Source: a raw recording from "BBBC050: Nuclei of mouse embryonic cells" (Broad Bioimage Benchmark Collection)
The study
3D fluorescence time-lapses of 15 live early mouse embryos, published as a benchmark for nucleus segmentation. Eleven embryos carry H2B-mRFP1 (IX71 microscope) and four H2B-mCherry (CV1000); "train" and "test" name these two sets, not treatments.

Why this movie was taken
It is one recording of that collection, not chosen for any event. It shows one live preimplantation embryo with H2B-mRFP1 and no recorded treatment or stimulus. Grey is histone H2B-mRFP1, marking chromatin, including that of any polar bodies; cell outlines are not labelled. Single panel, 20x oil lens. Each frame is a maximum projection of 51 planes 1.75 µm apart, so nuclei at different depths can overlap. Field 106 x 100 µm, 0.2 µm per pixel (raw 0.8 µm, enlarged 4x). There are 11 frames, 8 h 20 min apart, from 0 to 83 h 20 min after imaging began; times are inferred from file names and the 10 min acquisition interval. Time since fertilization is unknown. Only every 50th stack is archived, so whole divisions and movements can fall between frames and single nuclei cannot be tracked reliably. Lightly smoothed, fixed contrast, gamma 0.55, brightest spots clip; no registration or bleaching correction.

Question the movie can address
What happens, if anything, to the number, size, shape, brightness and arrangement of labelled nuclei over the recording?

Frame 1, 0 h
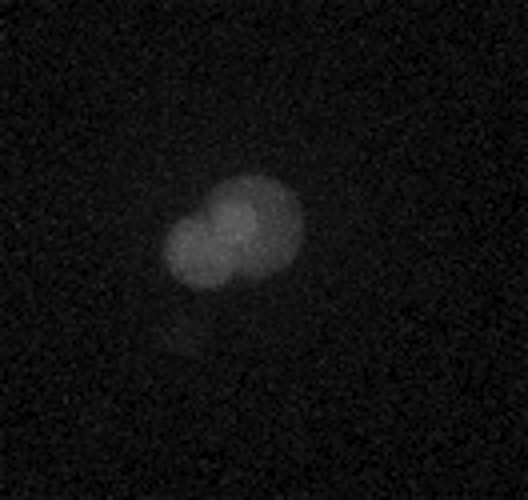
The system is a single mouse embryo before implantation, which normally develops on its own from stored maternal supplies and then its own genome. After fertilization, the egg and sperm chromatin form separate pronuclei that enlarge, replicate their DNA and meet near the centre; their envelopes break down and the chromosomes join on the first spindle. Cleavage then partitions the cytoplasm into ever smaller cells without growth, before compaction and formation of a blastocyst with trophectoderm and inner cell mass. H2B-mRFP1 is incorporated into nucleosomes, so this recording asks how nuclear number, size and arrangement change over about three and a half days.

The embryo is most probably a one-cell zygote in interphase with its pronuclei close together. Two smooth, round nuclei of unequal size, roughly 20 and 15 µm across, overlap near the middle, and their dim, diffuse H2B signal indicates decondensed chromatin rather than mitotic chromosomes. The larger is probably paternal, since the male pronucleus is usually bigger, but nothing here identifies parental origin. Two sister nuclei of a two-cell embryo stacked in depth are less likely. A round body about 8–9 µm across, roughly twice as bright as its surroundings, lies within the larger nucleus rather than only where the two overlap, and three other embryos of this collection show the same. It is probably the large nucleolus precursor body typical of mouse pronuclei (PMC6101414) holding excess reporter, since newly overexpressed H2B can collect in nucleoli before dispersing (PMC6165600, cultured cells); a small chromatin body lying above it remains possible. The very faint haze nearby could be a polar body.

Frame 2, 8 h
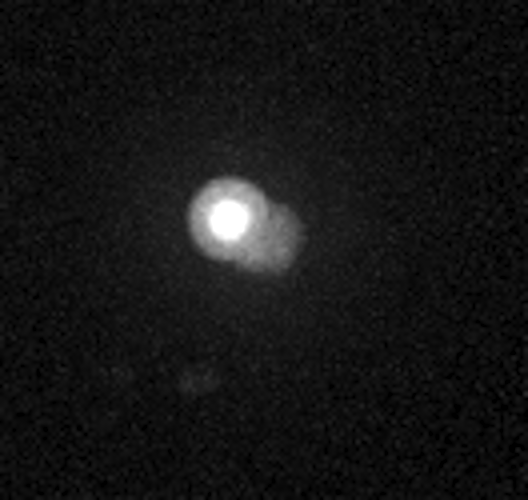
The embryo has probably completed its first cleavage unseen and is now at the two-cell stage, in interphase. The two nuclei are now alike, about 15 and 16 µm, whereas pronuclei usually keep enlarging until their envelopes break down; another embryo of this collection, already cleaved at this time, has two-cell nuclei of the same size. Their overlap would then mean that the sister cells lie one above the other, with the dimmer nucleus perhaps deeper. Persisting pronuclei cannot be excluded, because no spindle or division was recorded.

H2B-mRFP1 has risen strongly in both nuclei, so the embryo has probably kept translating the reporter and loading it into chromatin. The steepest rise is in a compact body about 8–9 µm across, centred within the brighter nucleus and too bright to measure. It is probably an internal body, such as a nucleolus precursor holding excess histone or chromatin not yet decondensed, because the already cleaved embryo also has very bright, though smaller, bodies inside both its nuclei. Such a body in only one of two sister nuclei is unexpected, and the projection cannot exclude a polar body lying above or below it. The faint haze persists, slightly displaced.

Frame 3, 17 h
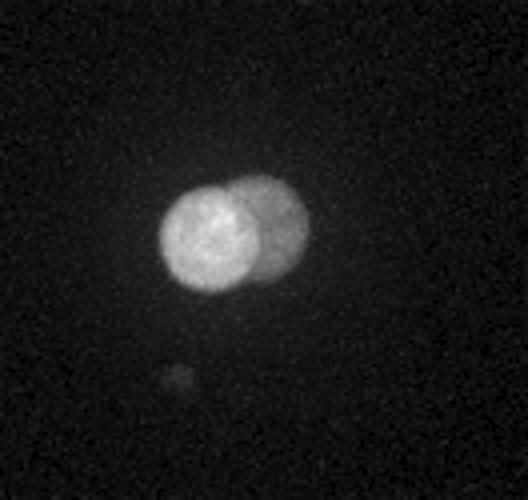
The embryo is probably still at the two-cell stage, in its long second interphase. Both nuclei have swollen, to about 20 and 21 µm, so shrinkage before 8 h followed by this growth fits new nuclei re-expanding after an unseen division better than persisting pronuclei. Each keeps a smooth outline and finely grained, decondensed chromatin. H2B-mRFP1 stays as bright or brighter in these larger nuclei, so total reporter has probably risen. In mouse embryos generally, DNA replication and major genome activation occur in this interphase, but this label cannot show either. The steady brightness difference between the nuclei probably reflects depth.

The compact, saturated body is gone, and only a modest brighter patch remains near its former place, while the nucleus around it has brightened. This fits excess histone leaving a nucleolus-like body for the surrounding chromatin, as overexpressed H2B does in cultured cells (PMC6165600), or compact chromatin loosening; in another embryo of this collection, bright bodies within the nuclei faded over the same interval. A polar body that moved or degenerated is less likely, since no comparably bright body appears elsewhere. The faint body away from the nuclei persists and looks more rounded, consistent with a polar body.

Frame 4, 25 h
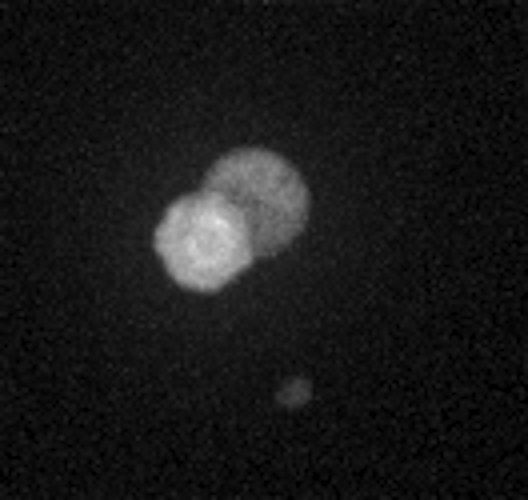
The embryo is still most probably at the two-cell stage, late in its second interphase. Both nuclei remain large, about 20 and 22 µm, with no mitotic figures, so the re-expansion seen by 17 h has levelled off. H2B-mRFP1 is no brighter, so reporter accumulation may have slowed, though bleaching could hide continued loading. In mouse embryos generally, two-cell blastomeres spend much of this cycle in a long G2, which fits two nuclei persisting since 8 h; developmental arrest cannot yet be excluded.

The brighter nucleus has become slightly angular, with its chromatin in a coarse, ring-like pattern. This may be chromatin around a nucleolus or early reorganisation before mitosis, but no separate chromosomes are visible.

The nuclei now overlap less, and the small presumed polar body lies roughly 20 µm from its earlier position. The embryo may have rolled, or the polar body may have drifted beneath the zona pellucida while the nuclei shifted within their cells.

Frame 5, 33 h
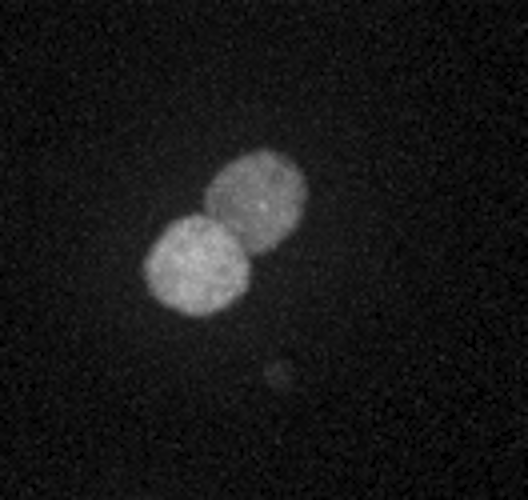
The embryo has still not divided and remains in a long second interphase. Two interphase nuclei, both now about 20 µm across, have persisted in every frame since 8 h, so the two-cell stage has lasted at least 25 h if the first cleavage came before 8 h, or about 17 h if it came just before 17 h. In two other embryos of this collection four nuclei are already present, but a third, whose zygote was in mitosis at 8 h, is only now in its second mitosis. This embryo is therefore among the later ones but not clearly delayed. A two-cell block, from culture or light stress for example, cannot be excluded by one time point. Persistent pronuclei in a blocked zygote also remain possible, because the first cleavage was never seen.

The coarse chromatin ring in the brighter nucleus has given way to finely grained, decondensed chromatin, which weakens the idea that it was preparing for mitosis. The bright dot in the other nucleus may be a compact heterochromatin focus. H2B-mRFP1 is roughly 20% dimmer in both nuclei, so synthesis no longer visibly outpaces dilution, turnover or bleaching.

The brighter nucleus has shifted about 5 µm, so the two now barely overlap. The presumed polar body has faded, probably through degeneration, although greater depth could also dim it.

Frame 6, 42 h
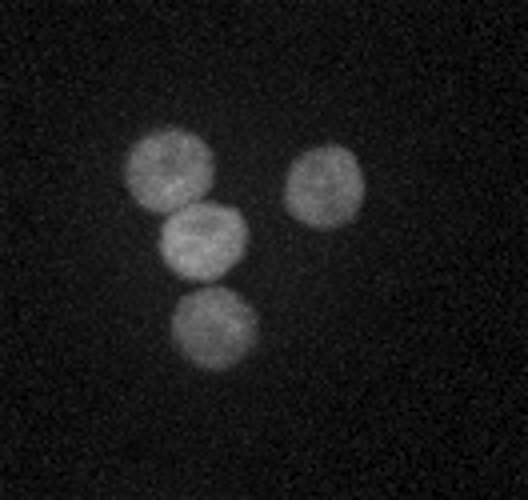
The embryo has reached the four-cell stage: both blastomeres divided since 33 h, unseen between frames, giving four round interphase nuclei. Blocked pronuclei are ruled out, because a zygote would have needed two divisions in about 8 h. If the first cleavage came before 8 h, the two-cell stage lasted at least 25 h, a long cycle from which both cells nevertheless divided; all three other embryos examined from this collection also had at least four nuclei by now.

The daughter nuclei are about 16–17 µm across, roughly 60% of the volume of their 19–20 µm parents. Cleavage halves the cytoplasm without growth, so the nuclei have shrunk somewhat less than the cells, if the cells divided evenly. Their similar sizes suggest fairly even division. All have decondensed chromatin, so mitosis and nuclear re-formation are over; darker patches in some may be nucleoli excluding histone. H2B-mRFP1 is dimmer than before division but remains clear in all four, consistent with inheritance, with any new loading too slow to offset turnover or bleaching.

The nuclei are now spread more widely, presumably one per blastomere. The presumed polar body is no longer detectable, consistent with degeneration, though it could be too faint or hidden.

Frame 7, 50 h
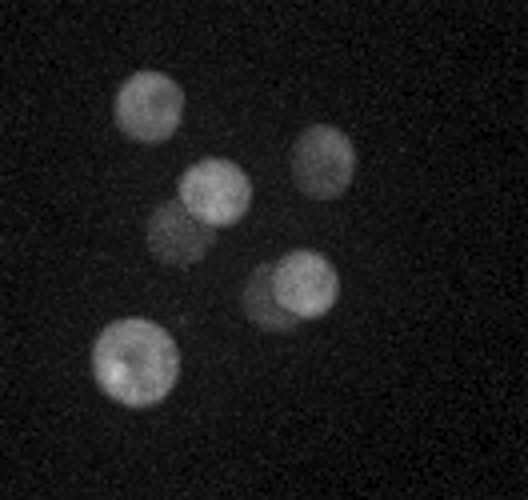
The embryo is partway through its third cleavage, probably at a seven-cell stage. Three of the four blastomeres have divided unseen, giving six nuclei about 13–14 µm across, while one nucleus of about 17 µm remains, matching its four-cell predecessors. Its cell has probably not yet divided, so the blastomeres are out of step, as is common in mouse embryos. A larger daughter, with an eighth nucleus hidden behind another, is less likely. The smaller nuclei have a little over half the parental volume, so reductive cleavage continues.

With the four-cell stage reached after 33 h, these divisions came within 17 h, a shorter cycle than the long second one and compatible with the roughly 11 h between the four- and eight-cell stages in cultured mouse embryos (PMC13186011). All nuclei are in interphase. The large nucleus has a dark, nucleolus-like patch and a bright focus, probably compact chromatin in the nucleus or overlying it, since the presumed polar body seen earlier was several times fainter; neither feature shows that mitosis is starting.

The nuclei are spread more widely and two pairs overlap, consistent with blastomeres stacked in three dimensions. The faintest nuclei probably lie deeper, although lower H2B-mRFP1 content is possible.

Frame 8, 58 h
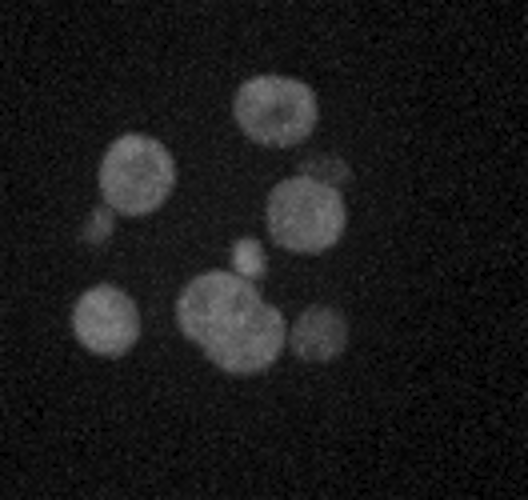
The embryo has probably reached the eight-cell stage, with the lagging blastomere dividing unseen since 50 h. Seven nuclei can be distinguished, including an overlapping pair, and a faint, partly hidden one is probably the eighth; none matches the earlier 17 µm nucleus with its bright focus. Several nuclei are now about 15–16 µm across, against 13–14 µm before, as expected if the earlier daughters have re-expanded during interphase. Two smaller ones, about 11 and 13 µm, may be the late daughters, though depth may make one look smaller. All have decondensed chromatin.

H2B-mRFP1 is dimmer in most nuclei, probably because division and swelling dilute it faster than synthesis replaces it, though bleaching could contribute.

Two chromatin bodies about 6–8 µm across lie between or beside the nuclei. One is brighter than the nuclei near it and several times brighter than the presumed polar body seen up to 33 h, so it is probably newly separated or newly exposed chromatin, such as a micronucleus or fragment left by a recent division. The fainter one could be the same or a polar body; a brighter polar body that had been hidden over a nucleus cannot be excluded. Compaction usually begins at this stage, but nuclei alone cannot show it.

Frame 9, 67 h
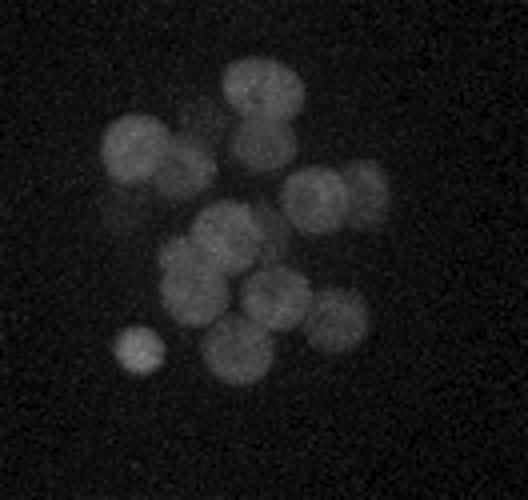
The embryo is probably nearing the end of its fourth cleavage, around the 16-cell stage. About 12 to 14 nuclei can be distinguished, several partly hidden, and two very faint patches may be deeper nuclei or polar-body remnants. Since 58 h held about eight, most blastomeres have divided unseen, so the cycles remain shorter than the long second one. Most nuclei are now about 13–14 µm across, against 15–16 µm, and all larger ones hold decondensed, interphase chromatin.

H2B-mRFP1 is dimmer in most nuclei, so its supply probably still lags behind the growing amount of chromatin, though bleaching could contribute. One round body at the edge of the cluster, about 10 µm across, is brighter and more compact. It could be a newly re-formed daughter nucleus, a condensing nucleus in a dying cell, or a displaced polar body.

Mouse embryos generally produce their first inside cells at this division, but overlap in projection cannot show which nuclei are inside.

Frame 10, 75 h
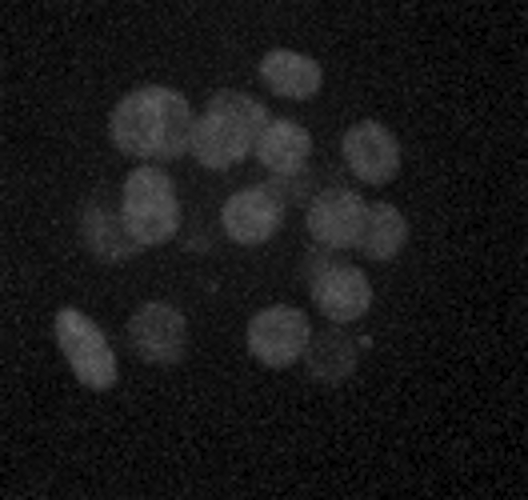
The embryo has probably passed the 16-cell stage and may be starting to form a blastocyst. About 17 to 19 nuclei can be distinguished, some very faint, against 12 or 13 before, so more blastomeres have divided unseen. Most are about 11–13 µm across with interphase chromatin; the broad one has a bright central band that suggests two overlapping nuclei.

The nuclei have spread apart, leaving a gap roughly 30 by 12 µm that could be an early blastocoel, made when outer cells pump ions inward and water follows. At the edge near it, one nucleus is stretched to about 18 by 8 µm, as expected for a flattened trophectoderm cell seen side-on. A metaphase plate would be more compact and brighter. Simple rearrangement remains possible, because neither membranes nor fluid are labelled.

The compact body from 67 h is gone. It may have been a young nucleus that expanded, perhaps becoming this flattened one. A small speck elsewhere could be a chromatin fragment or polar-body remnant.

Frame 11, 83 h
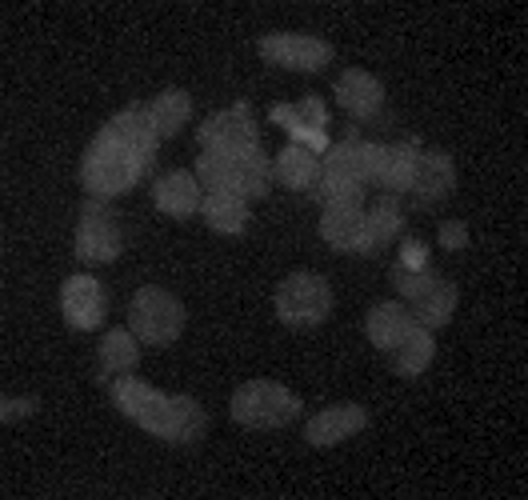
The embryo has become a cavitated blastocyst of about 30 cells, so most blastomeres have divided again unseen since 75 h. Its nuclei now form a ring about 80 µm across, against roughly 70 µm, around a largely empty centre. This strongly supports a blastocoel, presumably expanding as outer cells pump ions inward and water follows. Stretched nuclei lie along the rim, as expected for flattened trophectoderm seen edge-on; the two round ones within the cavity's outline are probably trophectoderm above or below it. Nuclei crowded along one side may include the inner cell mass, but projection and the absence of lineage markers prevent assignment.

One bright, irregular chromatin mass in that crowded region has condensed, probably in mitosis: its brightest part is a bar about 9 by 4 µm, as chromosomes aligned on a spindle would look from the side, although a fragmenting dying nucleus is possible. A bright body about 6 µm across may be pyknotic chromatin, a polar body or mitotic chromatin. H2B-mRFP1 is slightly dimmer in most nuclei, consistent with continued dilution or bleaching. Despite its long second cycle, this embryo retained the capacity to cavitate.

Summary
A preimplantation mouse embryo divides without growing, then sorts its cells into an epithelium around a fluid cavity. This embryo began with two unequal nuclei, probably pronuclei (0 h), and was probably at the two-cell stage by 8 h. H2B-mRFP1 rose strongly at first, probably because new reporter was being loaded into chromatin. Two nuclei persisted until 33 h, both about 18–21 µm across from 17 h, a long second cycle that was late but not exceptional: of three other embryos examined, one was only entering the four-cell stage then and two had four nuclei. Cleavage followed: four nuclei at 42 h, about seven at 50 h, about eight at 58 h, 12–14 at 67 h, 17–19 at 75 h and about 30 at 83 h. Nuclei became smaller overall and dimmed progressively after 17 h, as total chromatin increased; dilution, turnover and bleaching cannot be separated. By 83 h, nuclei ringed a largely empty centre, strongly supporting a blastocoel. In mouse blastocysts generally, outer cells pump ions inward and water follows (PMC3162003).

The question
The movie answers this partly. It clearly shows nuclear number rising from two (0–33 h) to four (42 h) and roughly 30 (83 h), although overlap makes counts approximate from 50 h. Typical diameters fell from about 19–20 µm at 33 h to 16–17 µm at 42 h and 11–13 µm at 75 h. Round nuclei were joined by stretched ones, first at 75 h and along the rim at 83 h. H2B-mRFP1 brightness rose by 8–17 h and then declined, but depth and bleaching prevent measurement of its content. Nuclei scattered, clustered, then formed a ring. Division times, lineages, cell fates and fluid cannot be established from these frames.

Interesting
1. A round body 8–9 µm across was brighter than the rest of the larger nucleus at 0 h, and a very bright one of similar size lay in one nucleus at 8 h; it was gone by 17 h. The 0 h body also appeared in three other embryos. It may be a nucleolus precursor storing excess H2B that later enters chromatin, as overexpressed H2B does in cultured cells (PMC6165600). I am moderately sure at 0 h and less sure at 8 h, where a polar body could overlie the nucleus. Check the single planes, then co-label nucleoli and vary the reporter dose.

2. Nuclear volume fell to about 60% from two to four cells, and later diameters also imply less than halving per division. If cell volume halved each time, the nuclear share of each cell rose, as measured in other mouse embryos (PMC4913252), which might influence cycle timing or transcription. I have moderate confidence, since nuclei also swell during interphase. Measure 3D nuclear and cell volumes at matched cycle phases using a membrane marker.

3. At 83 h, a bright, irregular chromatin mass and a separate compact body appeared among decondensed nuclei. They could reflect mitosis, or death removing defective cells. Condensation is clear in the mass, and its bar-like core favours mitosis, but the cause is uncertain. Follow it at short intervals, then stain for phospho-histone H3 and cleaved caspase-3.

